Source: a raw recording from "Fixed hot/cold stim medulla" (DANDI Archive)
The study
Live larval zebrafish are imaged by two-photon microscopy while the water flowing past them is warmed and cooled, to ask how neurons of the medulla represent hot and cold.

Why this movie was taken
It is one of many; optical planes were recorded one after another, each during its own run of the temperature sequence. This is plane index 7 of fish 94 (5 days post fertilisation, nac -/-; Elavl3-H2B:GCaMP6s), aimed at the medulla; neighbouring regions may be included. GCaMP6s is in neuronal nuclei: each small spot is a nucleus, brighter when its neuron is active. One grey panel, 0-1068 s, 171 frames, each a 6.3 s average of 15 raw frames, so faster changes are blurred. Pixels 0.893 µm; light smoothing, fixed contrast, no motion or bleaching correction. Speckle is photon noise; focus may drift; the picture may be rotated or mirrored. Approximate water temperature: 24.7 °C at first; cools to 19.3 (35-81 s); back to 24.8 by 109 s; warms in steps to 32.8 (140-228 s); cools to 19.4 (310-416 s); warms to 24.5 (501-547 s) and 31.0 (629-662 s); cools to 25.7 (737-811 s) and 19.0 (871-927 s); warms to 28.1 (974-1014 s), dips to 25.4, then 28.4 at the end.

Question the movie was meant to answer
Does the fluorescence of nuclei in this plane change with water temperature, and if so which nuclei, where, and during which parts of the sequence?

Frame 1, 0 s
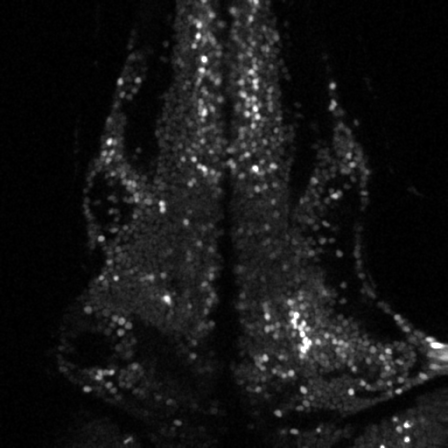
This is the hindbrain of a living 5-day-old zebrafish, where medullary neurons receive sensory input and help shape swimming commands. Heat and cold are known from other work to reach it largely through trigeminal sensory neurons in the skin of the head, whose axons enter the hindbrain; downstream cells can report absolute temperature, its rate of change, or both. Here each neuron carries GCaMP6s in its nucleus. Firing raises calcium, which spreads into the nucleus and brightens it, but slowly, so the signal outlasts the spikes by seconds.

The water is near 24.7 °C, before the first cooling, so this frame is a baseline. Densely packed nuclei flank a dark midline. The narrow part is probably caudal medulla, widening rostrally toward probable cerebellum and tectal edge. Bright nuclei form paired longitudinal bands beside the caudal midline, while a compact bright cluster in the wide region is strong on one side only, perhaps because the fish is tilted and the two sides are cut at different depths.

Most nuclei are dim. The bright ones may be spontaneously active, or simply contain more indicator; one frame cannot separate these. The coming temperature changes will test which of them respond, and whether dim neurons are recruited.

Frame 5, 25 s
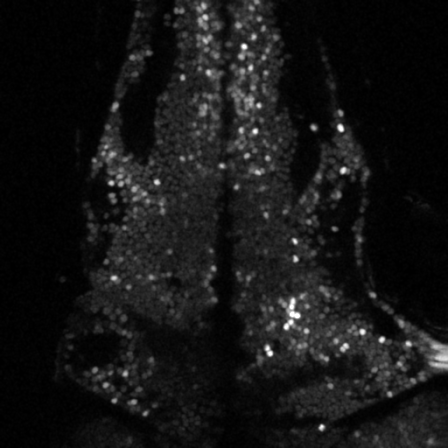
The water is still near 24.7 °C, so nothing here can be a response to cooling. Most of the change is probably the brain settling through the focal plane during the first 13 s, so that different neurons are being sampled. Tissue boundaries shift along with the nuclei: the dark, nucleus-poor areas in the wide region change shape, the bright nuclei beyond its edge drop out, and the lower part of the one-sided bright cluster is lost while its core remains. The paired bands beside the caudal midline persist but contain partly different nuclei, so brightness changes there cannot be read as activity.

From 19 to 25 s the surrounding tissue is steadier, yet a pair of nuclei on the medial side of the cluster and two nuclei lateral to it brighten clearly. These neurons may be firing spontaneously at constant temperature, although residual drift could also bring them into focus. The original plane is therefore a poor baseline; this later one is better for the cooling about to begin.

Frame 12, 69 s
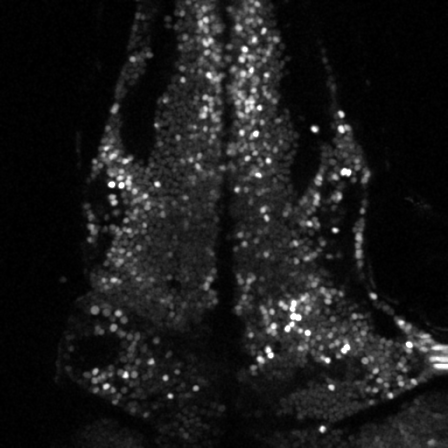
Cooling is accompanied by a broad rise in nuclear calcium, probably as cold-driven sensory input recruits hindbrain neurons. The population first goes quiet: between 25 and 31 s, in steady tissue and water still near 24.7 °C, the brightest nuclei of the caudal bands lose about a quarter of their signal, perhaps a spontaneous lull, and stay low at 38 s. From 43-50 s many are brighter, and they keep climbing through 69 s, when the water is well on its way to 19.3 °C. Part of the band rise is therefore recovery: compared with 19-25 s, the brightest band nuclei gain about 30%, the lateral groups on both sides 50-60%. Nuclei around the one-sided rostral cluster also brighten. Many of these nuclei hold their positions, so focus drift alone is unlikely.

The dense, dim field between midline and lateral groups changes little, which argues against cold simply brightening all the indicator, although that could add to the signal. A few nuclei do the reverse: one at the midline and one at the medulla's lateral edge fade after 38 s, perhaps suppressed by cold or ending spontaneous activity. Cold level, cooling rate and swimming-related activity remain unseparated; rewarming will help.

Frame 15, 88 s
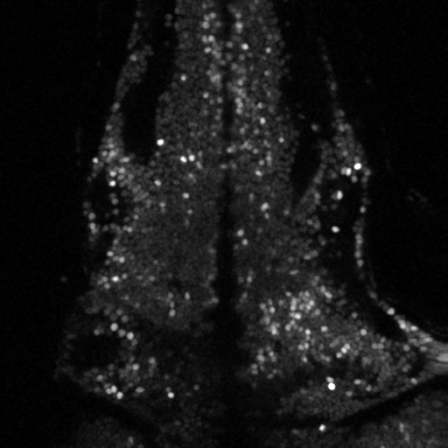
The cold-associated activity is collapsing as cooling ends and rewarming begins. Caudal medullary nuclei beside the midline are already slightly dimmer at 75 s, before the minimum near 81 s, then fade steeply through 82 and 88 s, while the water is still well below its starting temperature. Lateral groups and the rostral cluster fade mostly after 75 s; even the chain of nuclei at the cluster's core, intense throughout cooling, loses about a third of its signal by 88 s. The plane is steady from 75 to 82 s, and nuclear GCaMP6s clears slowly, so firing in the caudal bands probably fell before rewarming. This favours sensitivity to cooling rate, or adaptation, over a pure report of absolute cold.

A few neurons oppose the trend. A nucleus at the rostral margin, just beyond the cluster, brightens from about 63 s and stays intense through 88 s, so it may signal cold itself. A nucleus at the medulla's lateral edge is faint at 75 s, rises by 82 s and is brightest at 88 s; a close pair nearer the midline also becomes prominent. These may respond to warming or be released from cold suppression, although the first rise began around the turn. By 88 s the tissue has moved moderately in focus, so the last losses are less certain than the first.

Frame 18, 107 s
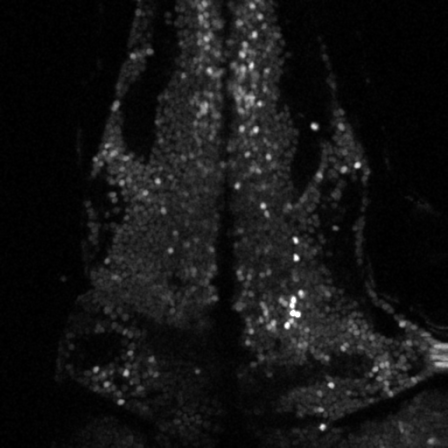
Rewarming coincides with the return of neurons that had briefly dimmed, while most of the cold-activated rostral population keeps fading. Within the one-sided cluster, the short chain of nuclei that was intense throughout cooling recovers in place by 94 s and stays bright through 107 s, as the water nears 24.8 °C. Its dip at 88 s lasted only a frame or two, so warming did not switch these cells on; they look tonically active, perhaps with a transient inhibition at the turn.

Two nuclei caudal to the chain, roughly in line, emerge at 94 s and are bright from 101 s. They are probably the same two that were bright at 25-50 s, before and early in cooling, and then faded as the water chilled. By 94-101 s the tissue has also returned close to the plane seen at 19 s. Rebound from cold suppression is possible, but refocusing onto spontaneously active cells is at least as likely.

The medullary bands beside the midline also recover, first on the same side as the chain and then on both, partly with different nuclei. Widening dark gaps rostrally indicate continuing focus drift, so these recruits are uncertain too.

The rostral-margin nucleus, intense since the cold, fades from 101 to 107 s as warming continues. The lateral-edge nucleus and close pair noted at 88 s also fade, making sustained warming responses less likely for them.

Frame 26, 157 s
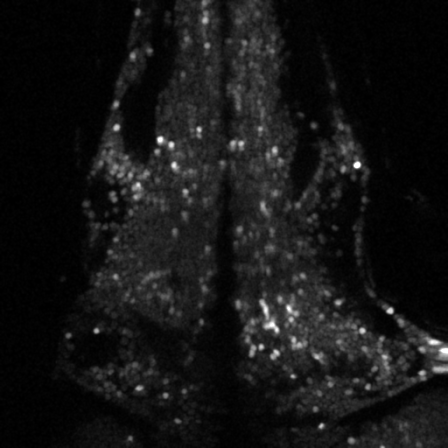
Firing in this plane outlasts the rewarming. While the water holds near 24.8 °C (109-140 s), the caudal medullary bands keep brightening on both sides of the midline to 138 s, and from 119 s they do so in a fairly steady plane. Most of the one-sided rostral chain stays bright too, although its most rostral members and one of the two caudal nuclei weaken by 126 s. Slow indicator clearance alone is unlikely to explain a signal this long. Sustained rebound, spontaneous firing or swimming-related activity fits better. The tissue moved through focus between 107 and 119 s, however, so these are partly different cells from those sampled during cooling.

As stepped warming begins, the brain itself moves. By 151 s nuclei are smeared lengthwise, and by 157 s different nuclei and tissue gaps occupy the plane. The fish may have struggled or swum, perhaps provoked by warmth. But the tissue also slid along the body axis by 1-2 µm during the first rewarming and does so again here, so warming may move the preparation itself. Loss of the bands and chain therefore cannot be read as heat suppression. New bright nuclei at the medulla's margin and beside the midline, already emerging at 151 s, are only candidate heat responders.

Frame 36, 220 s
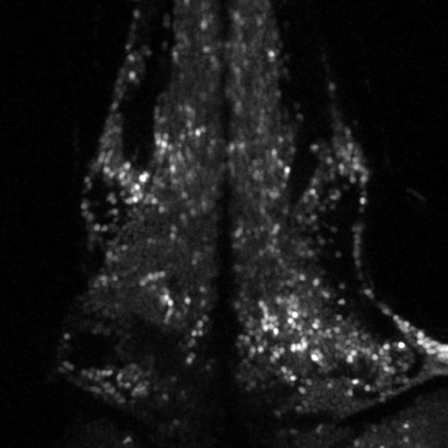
Warming toward 32.8 °C is now accompanied by broad recruitment of hindbrain neurons, with the strongest rise near the hot end. The first clear responders lie in the lateral group opposite the rostral cluster: three nuclei that were faint at 24-25 °C switch on between 157 and 170 s, as the water passes roughly 28-29 °C, and remain bright through 220 s. Elsewhere the increase up to 207 s is modest; a few nuclei near the midline opposite the rostral cluster emerge by 201-207 s. By 220 s many nuclei throughout the rostral cluster, those opposite nuclei and both lateral groups are bright.

The brain shifts again at 188 s, but by 207 s the plane resembles that at 170-176 s. Many nuclei then brighten near their existing positions, so refocusing alone is unlikely. The late surge suits a high-temperature threshold or accumulated warming, though heat-driven arousal or swimming could also recruit this many cells. GCaMP itself usually dims with warmth, which argues against a direct optical effect.

The margin nucleus and midline pair flagged at 157 s are weaker now, so they no longer look like sustained heat responders.

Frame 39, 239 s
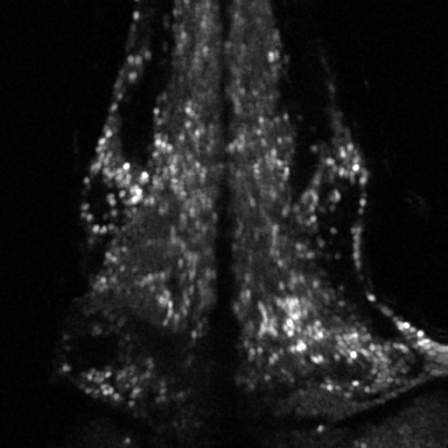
Hindbrain activity persists as the water reaches 32.8 °C at 228 s and stays hot, while the brain moves repeatedly, perhaps because the fish struggles or swims. Nuclei are drawn out along the body axis at 226 s, sharper at 232 s and smeared again by 239 s. The broad recruitment in the cluster and lateral groups at 220 s appeared before the strongest smearing, so blur did not create it; the neurons could be carrying heat input, premotor drive or both.

Both lateral groups stay bright, as does much of the rostral cluster, where a patch just lateral to a medial chain of nuclei strengthens through 239 s. Activity also spreads into the medulla opposite the cluster, a field that stayed dim during cooling: its mean signal is now about 1.6 times that at 207 s. Sustained activity in the heat fits, although slow indicator decay and shifting focus contribute. Near the midline, an isolated pair of nuclei and most of those recruited opposite the cluster are lost by 226 s as the tissue shifts, so their disappearance cannot be read as adaptation. The newly brighter streaks beside the midline are equally uncertain.

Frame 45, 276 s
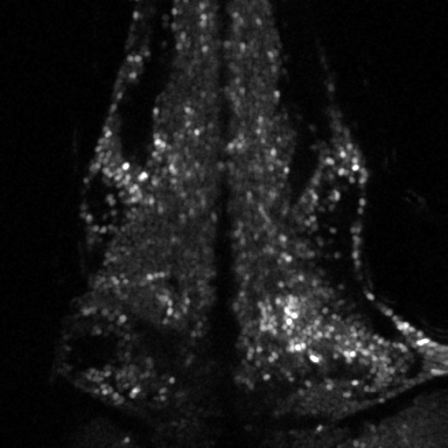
Activity near the midline runs down while the water stays near 32.8 °C, so these medullary neurons do not simply report absolute heat. The streaks called uncertain at 239 s sharpen at 245 s into many bright nuclei, especially on the side opposite the rostral cluster, which supports real activity there. They fade from 251 s, and by 276 s that column is mostly dim. The brain shifts again around 264 s, but a fine oblique process beside the midline and a short transverse row of nuclei look alike at 251 and 276 s, so much of the fading is probably real. It could reflect adaptation, sensitivity to warming, or the end of a swimming bout.

The lateral groups and rostral cluster decline less, and two lateral nuclei opposite the cluster stay bright in place throughout. Slow indicator decay alone is unlikely to sustain this. Both were faint until warming passed about 28 °C at 157-170 s and have stayed bright since, so tonic heat activity is more likely than unusually strong labelling; cooling should test this. Discrete caudal nuclei emerging at 270-276 s may reflect sharper focus.

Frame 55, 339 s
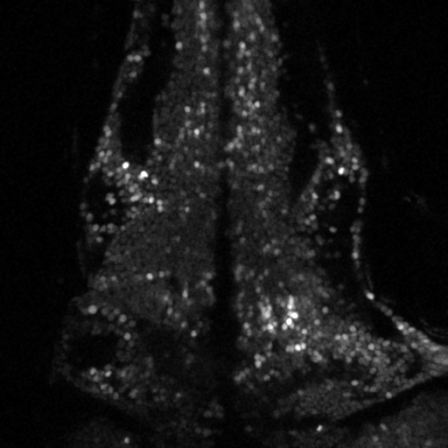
Early cooling is accompanied by a small revival of activity in the caudal medulla, even though the water should still be warmer than at the start. The bands beside the midline are subdued at 308-320 s, but by 339 s, about 30 s into the ramp from 32.8 °C, more discrete nuclei are bright, mainly on the side of the rostral cluster. Their brightest nuclei gain only about 20% there and nothing on the other side, far less than in the first cooling. The tissue also smears around 327 s and the oblique process is lost by 339 s, so refocusing or swimming-related activity could explain it. This is weak evidence for sensitivity to falling temperature at warm levels.

The rostral cluster narrows instead: its broad lateral part dims, while two columns of nuclei stay bright. The medial column had already strengthened by 289-295 s at constant heat, so cooling did not start it. One nucleus rostral to them is bright at 276 and 320 s but not between, probably because the plane is shifting.

The two persistent lateral nuclei remain bright, but the water is still too warm to test whether they need heat.

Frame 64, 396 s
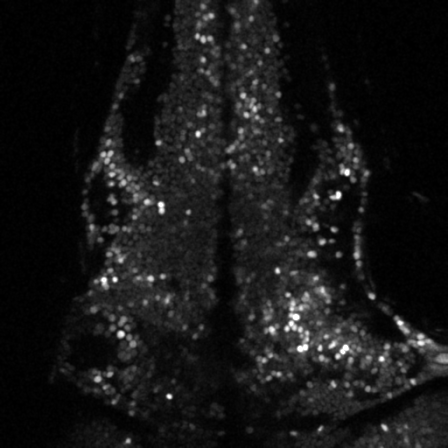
The hindbrain is recruiting a second, wider set of neurons as cooling carries the water below its starting temperature. The caudal bands stay active through 364 s but are mostly dim by 377 s, although the water is still cooling, so cooling rate alone does not explain them. The plane shifts in that gap, however, so some of the loss may be refocusing.

From 377 s the tissue holds much steadier. Many nuclei then brighten in place through 396 s: a row spreading laterally through the rostral cluster, scattered cells around its caudal edge, lateral groups on both sides, and caudal band nuclei on both sides of the midline. This late recruitment starts near 23 °C, resembles the first cooling and suits a cold threshold or accumulated cooling, though swimming-related activity remains possible.

The cluster's lateral column stays bright throughout, so it is not reporting cold specifically. The two persistent nuclei in the lateral group opposite the cluster fade step by step from 345 to 377 s, while their neighbours stay recognisable and the water falls from about 28 to 24 °C. Having switched on as the water warmed, they now switch off as it cools, so they are good candidates for tonic heat neurons; slow focus drift may add to the fade.

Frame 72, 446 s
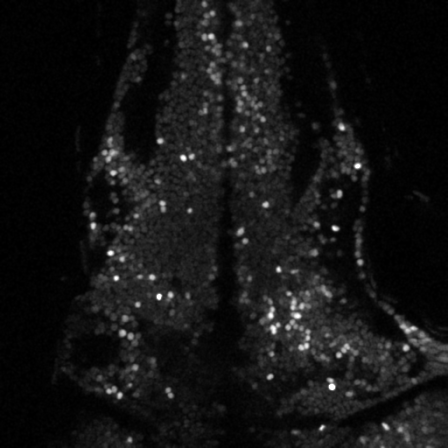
The hindbrain's cold-associated activity peaks around the end of cooling, then runs down while the water stays near 19.4 °C. Recruitment continues to 415-421 s in the caudal bands beside the midline, both lateral groups and the lateral spread of the rostral cluster. All have begun to fade by 427 s and are much dimmer by 446 s. Most tissue landmarks hold still, so many of these neurons have probably reduced their firing, through adaptation or because the temperature stopped falling. This weakens the cold-threshold reading at 396 s as an account of sustained activity. It also argues against cold directly brightening the indicator, which should have persisted.

A minority behaves differently. Two nuclei opposite the cluster, prominent by 415 s, stay bright; one near the rostral margin strengthens from 421 s, and the cluster's medial column remains active. They may signal sustained cold, or fire spontaneously once the cold-driven population quiets. Newly prominent nuclei near the midline by 440 s are less certain, since slight focus drift could contribute there.

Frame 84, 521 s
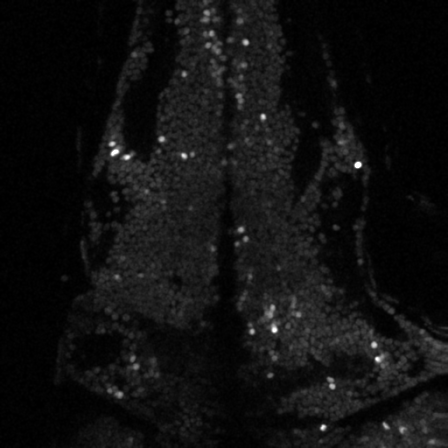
Hindbrain neurons that outlasted the cold-driven burst are shutting down, some already during the cold and others as warming begins. During the hold near 19.4 °C, broad activity keeps declining: the lateral groups dim, and the caudal bands, still strong at 459 s, thin out by 496 s. The two nuclei opposite the rostral cluster fade by 471 s, so they no longer look like sustained cold reporters.

The cluster's two columns stay bright into the cold, but the lateral one is already weakening by 496-502 s, before warming starts at 501 s. Between 509 and 521 s it nearly disappears and the medial one weakens. Nearby tissue holds position, so firing probably fell; warming may hasten a decline that was under way. The nucleus near the rostral margin behaves differently: it stays intense to 509 s, then dims sharply by 521 s, as best fits sustained cold. It was also intense around the first cold minimum.

Two nuclei in the cluster's far lateral part, faint through the cold, brighten from 515 s and are intense at 521 s in unchanged surroundings. They are likely warming responders. A few bright nuclei at the caudal end of the lateral group opposite the cluster, which emerged late in the cold, persist through the transition, unlike these temperature-linked changes.

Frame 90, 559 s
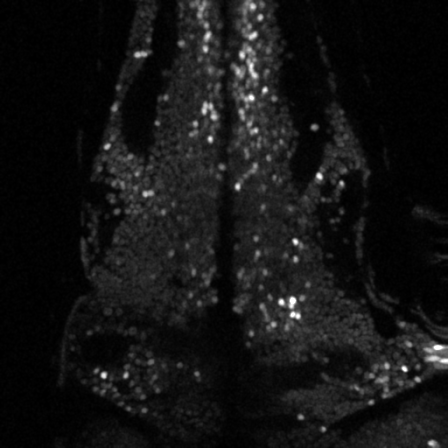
Warming first quiets this plane of the hindbrain, and a new wave of activity starts only as warming ends. From 521 to 534 s the tissue holds steady while the caudal bands and the rostral cluster's columns dim in place, so firing probably falls as the water warms. The two far-lateral warming responders peak near 527 s and fade by 540 s, before warming ends. They therefore appear to signal the start of warming from cold, not warmth or warming throughout.

The plane then shifts between 540 and 553 s. The oblique process beside the midline, lost by 339 s, returns, and the brightest lateral nuclei, still strong at 547 s, largely disappear. Neurons first seen at 553 s may therefore simply have moved into focus. By 559 s, however, many have brightened in place: both caudal bands, a compact group in the cluster and the far rostrolateral groups on both sides.

This resembles the caudal rise after the first rewarming, as a delayed rebound would. The tissue is also back at the depth sampled at 119-138 s, so part of the resemblance is that the same cells are in view. Swimming remains an alternative.

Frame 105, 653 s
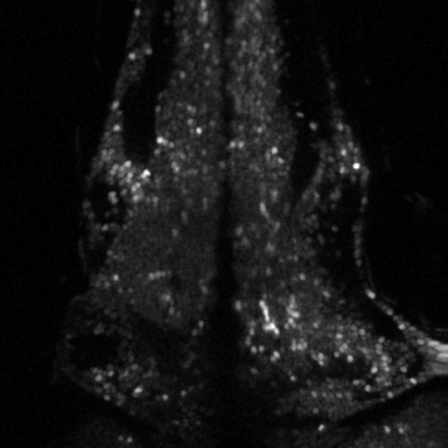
Caudal hindbrain neurons stay active through the hold near 24.5 °C. Both bands beside the midline remain bright in a steady plane to 603 s and are still prominent at 622 s. That is 75 s after warming ended, too long for slow indicator decay, so a brief rebound is unlikely. As in the earlier hold, it looks more like sustained activity at moderate temperature, or a lasting internal state. One isolated nucleus lateral to the medulla brightens by 578 s and stays bright to 641 s, so renewed warming did not start its activity; it was bright in the earlier hold too, when the same plane was in view.

Warming resumes at 629 s. By 641 s the bands are mostly dim, but the tissue edge rostrally and the cluster's cell pattern have changed, so suppression by heat is unproven. By 653 s many rostrolateral nuclei and both lateral groups are bright, as in the first heating. They include the nuclei of the lateral group opposite the cluster that switched on in the first heating, again as the water passes about 28-29 °C. Some rostrolateral nuclei had already brightened by 622 s, before warming, and the plane keeps shifting, so heat recruitment is probable for the lateral group but uncertain elsewhere.

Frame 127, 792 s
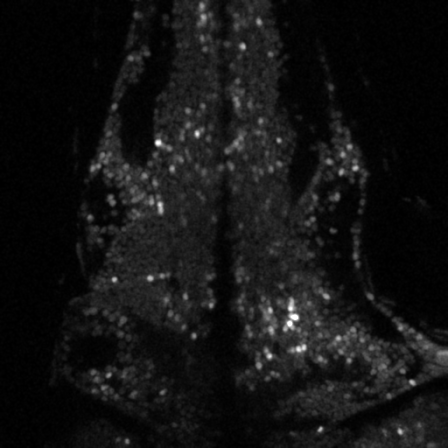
Holding the water near 31 °C keeps much of the hindbrain active, and cooling then quiets it. From 653 to 678 s, as warming ends, the lateral groups, rostral cluster and scattered medullary nuclei brighten. The transverse row and oblique process stay in view, so heat recruitment now looks stronger. Much of it is still present at 748 s, despite motion smearing at 722 s, so it is not simply a warming-rate signal. Arousal or swimming remains possible. The medulla opposite the cluster does not flare as it did at 32.8 °C.

After cooling starts at 737 s, many medullary nuclei dim by 766 s and more by 792 s. No broad caudal surge appears, so falling temperature alone is not sufficient. This ramp is somewhat slower than the earlier two (0.08 against 0.12 °C/s) but, above all, the water has not yet gone below its starting temperature.

Two bright nuclei in the lateral group opposite the cluster, the same that were on during the first heating, persist to 766 s, then fade progressively to less than half by 792 s, near 27 °C. Successive frames change little through the fade and neighbouring cells stay recognisable, so these neurons probably report heat, although refocusing is not excluded. The cluster's medial column also disappears while its lateral column stays bright; altered cell patterns make that loss less certain.

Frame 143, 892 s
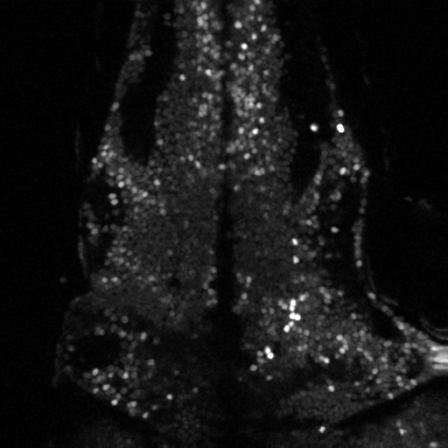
Renewed cooling is again recruiting the caudal medulla. During the end of the slow ramp and the hold near 25.7 °C, the bands beside the midline rise only modestly and unevenly. The plane then drifts between 842 and 861 s: the transverse row of nuclei opposite the rostral cluster is lost and others appear, so the slight brightening before cooling starts at 871 s may be refocusing. From 873 to 892 s the tissue is steadier, and many band nuclei brighten near their positions, most strongly on the cluster's side, at an estimated 23 °C. This ramp is only slightly faster than the preceding slow one (0.10 against 0.08 °C/s) but carries the water below its starting temperature, so the temperature reached probably matters more than cooling rate; swimming-related drive remains possible.

Two isolated nuclei lateral to the medulla, faint at 861 s, become intense by 892 s. Both were also bright at 25 s, before any cooling, and the plane has returned close to that depth, so they are not specific cold responders. A pair in the medial rostral cluster and two nuclei caudal to the cluster are already bright by 873 s, too early to credit cooling, and they too were bright at 25 s. The cluster's lateral column stays bright throughout this cooling.

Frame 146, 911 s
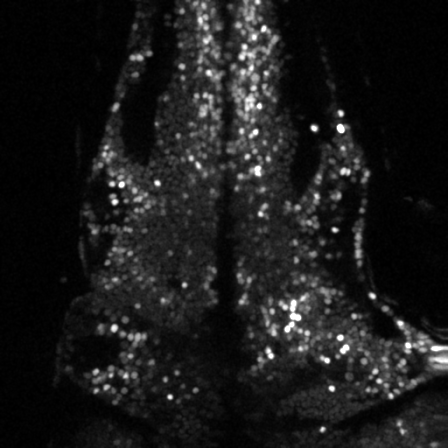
The cold-associated recruitment now spreads from the caudal medulla to much of the hindbrain as the water falls to an estimated 21 °C. Both caudal bands brighten progressively through 911 s, still most strongly on the rostral cluster's side. The lateral groups follow, and sparse nuclei appear in the previously dim medulla rostral to the bands, growing clearer from 905 s. Most landmarks stay put, so these neurons are probably firing more as cold input accumulates, although swimming-related drive could contribute.

This widening repeats the pattern of the earlier coolings.

The two isolated lateral nuclei stay intense. The pair caudal to the cluster, bright before cooling, fades by 898-911 s, as it did during the first cooling, so cold may suppress these two neurons, with focus drift as the alternative. In the rostrolateral group opposite the cluster, some nuclei brighten while others vanish at its edge, so slight focus drift may contribute there.

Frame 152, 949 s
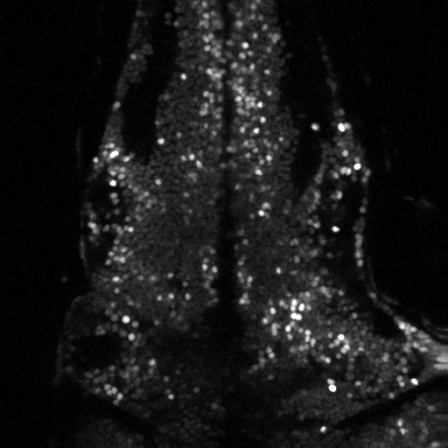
The caudal medulla's cold-driven surge is ending, although the water is at its coldest. Both bands beside the midline drop between 911 and 917 s and dim further by 924 s, before cooling ends at 927 s, then change little through 949 s near 19 °C. A row of nuclei along the lateral strip vanishes at the first drop and a nucleus appears at the medulla's edge, so refocusing explains part of it. Bands that stop rising in the coldest water suggest adaptation or a slowing temperature change.

Other neurons gain activity during the cold. Nuclei at the caudal end of the lateral group opposite the rostral cluster brighten in place from 930 s, and small groups flanking the rostral midline strengthen more modestly. The same lateral nuclei also came on late in the previous cold hold, and the nucleus at the rostral margin is intense again, as in both earlier cold periods. These cells are the best candidates for signalling sustained cold. Of the two isolated lateral nuclei, one weakens while the other stays bright; the cluster's columns also persist.

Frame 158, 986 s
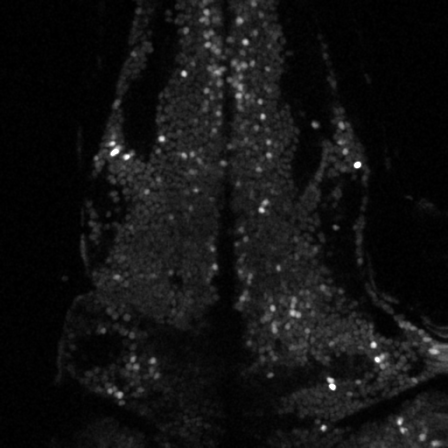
Renewed warming is quieting hindbrain neurons that had stayed active through the cold. During the hold near 19 °C the decline is gradual: by 967 s the rostral cluster's lateral patch and both lateral groups have dimmed, in keeping with adaptation. After warming starts at 974 s the fall steepens. By 986 s the caudal bands, the groups flanking the rostral midline and the cluster's brightest column are all much dimmer. That column was undiminished until 974 s, then lost about half its signal in 12 s; it also dipped briefly at the first rewarming and was dim around the 501 s warming. Warming may inhibit it or withdraw cold-driven input.

Two nuclei in the cluster's far lateral part light up at 986 s. They occupy the same positions as the pair at 521 s, among the same dim neighbours, and were faint through the cold just before. They are therefore probably the same neurons, twice activated as the water passes about 20-21 °C on the way up. Refocusing is an unlikely cause, because the plane changes little between 974 and 986 s.

The caudal nuclei of the lateral group opposite the cluster stay intense, as do the rostral-margin nucleus and one lateral nucleus on the cluster's side. Their survival argues against a uniform optical dimming, while slow indicator clearance could still mask a recent drop in firing.

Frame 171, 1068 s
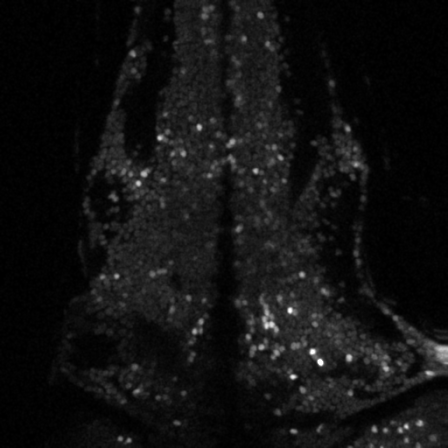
Rewarming is again followed by activity in the caudal medulla, but plane shifts obscure the last temperature changes. By 999 s and still at 1011 s, as the water climbs toward 28.1 °C, the bands beside the midline brighten, most strongly on the rostral cluster's side, as after the earlier rewarmings. The tissue is moving through focus between 986 and 999 s, toward the depth seen after the 501 s warming, so the rise may partly be the return of the same active cells to view. The cluster's bright column is also back by 999 s while warming continues. A lasting inhibition by warming is therefore unlikely, though that shift prevents calling it recovery in place. The two warming-onset neurons fade by 999-1005 s, again before warming ends. The intense lateral nuclei and the rostral-margin nucleus fade by 1005-1011 s, as expected for cold signals, with drift contributing.

Between 1011 and 1030 s the bands disappear and different nuclei and gaps come into view, so their loss cannot be called suppression. In the new plane, a close pair in the lateral cluster stays bright and nuclei flanking the rostral midline are prominent at 1068 s, with no clear link to the dip.

Overall, the caudal bands are active both when cooling takes the water below its starting temperature and after rewarming, which suggests mixed thermal and internal-state or motor drive.

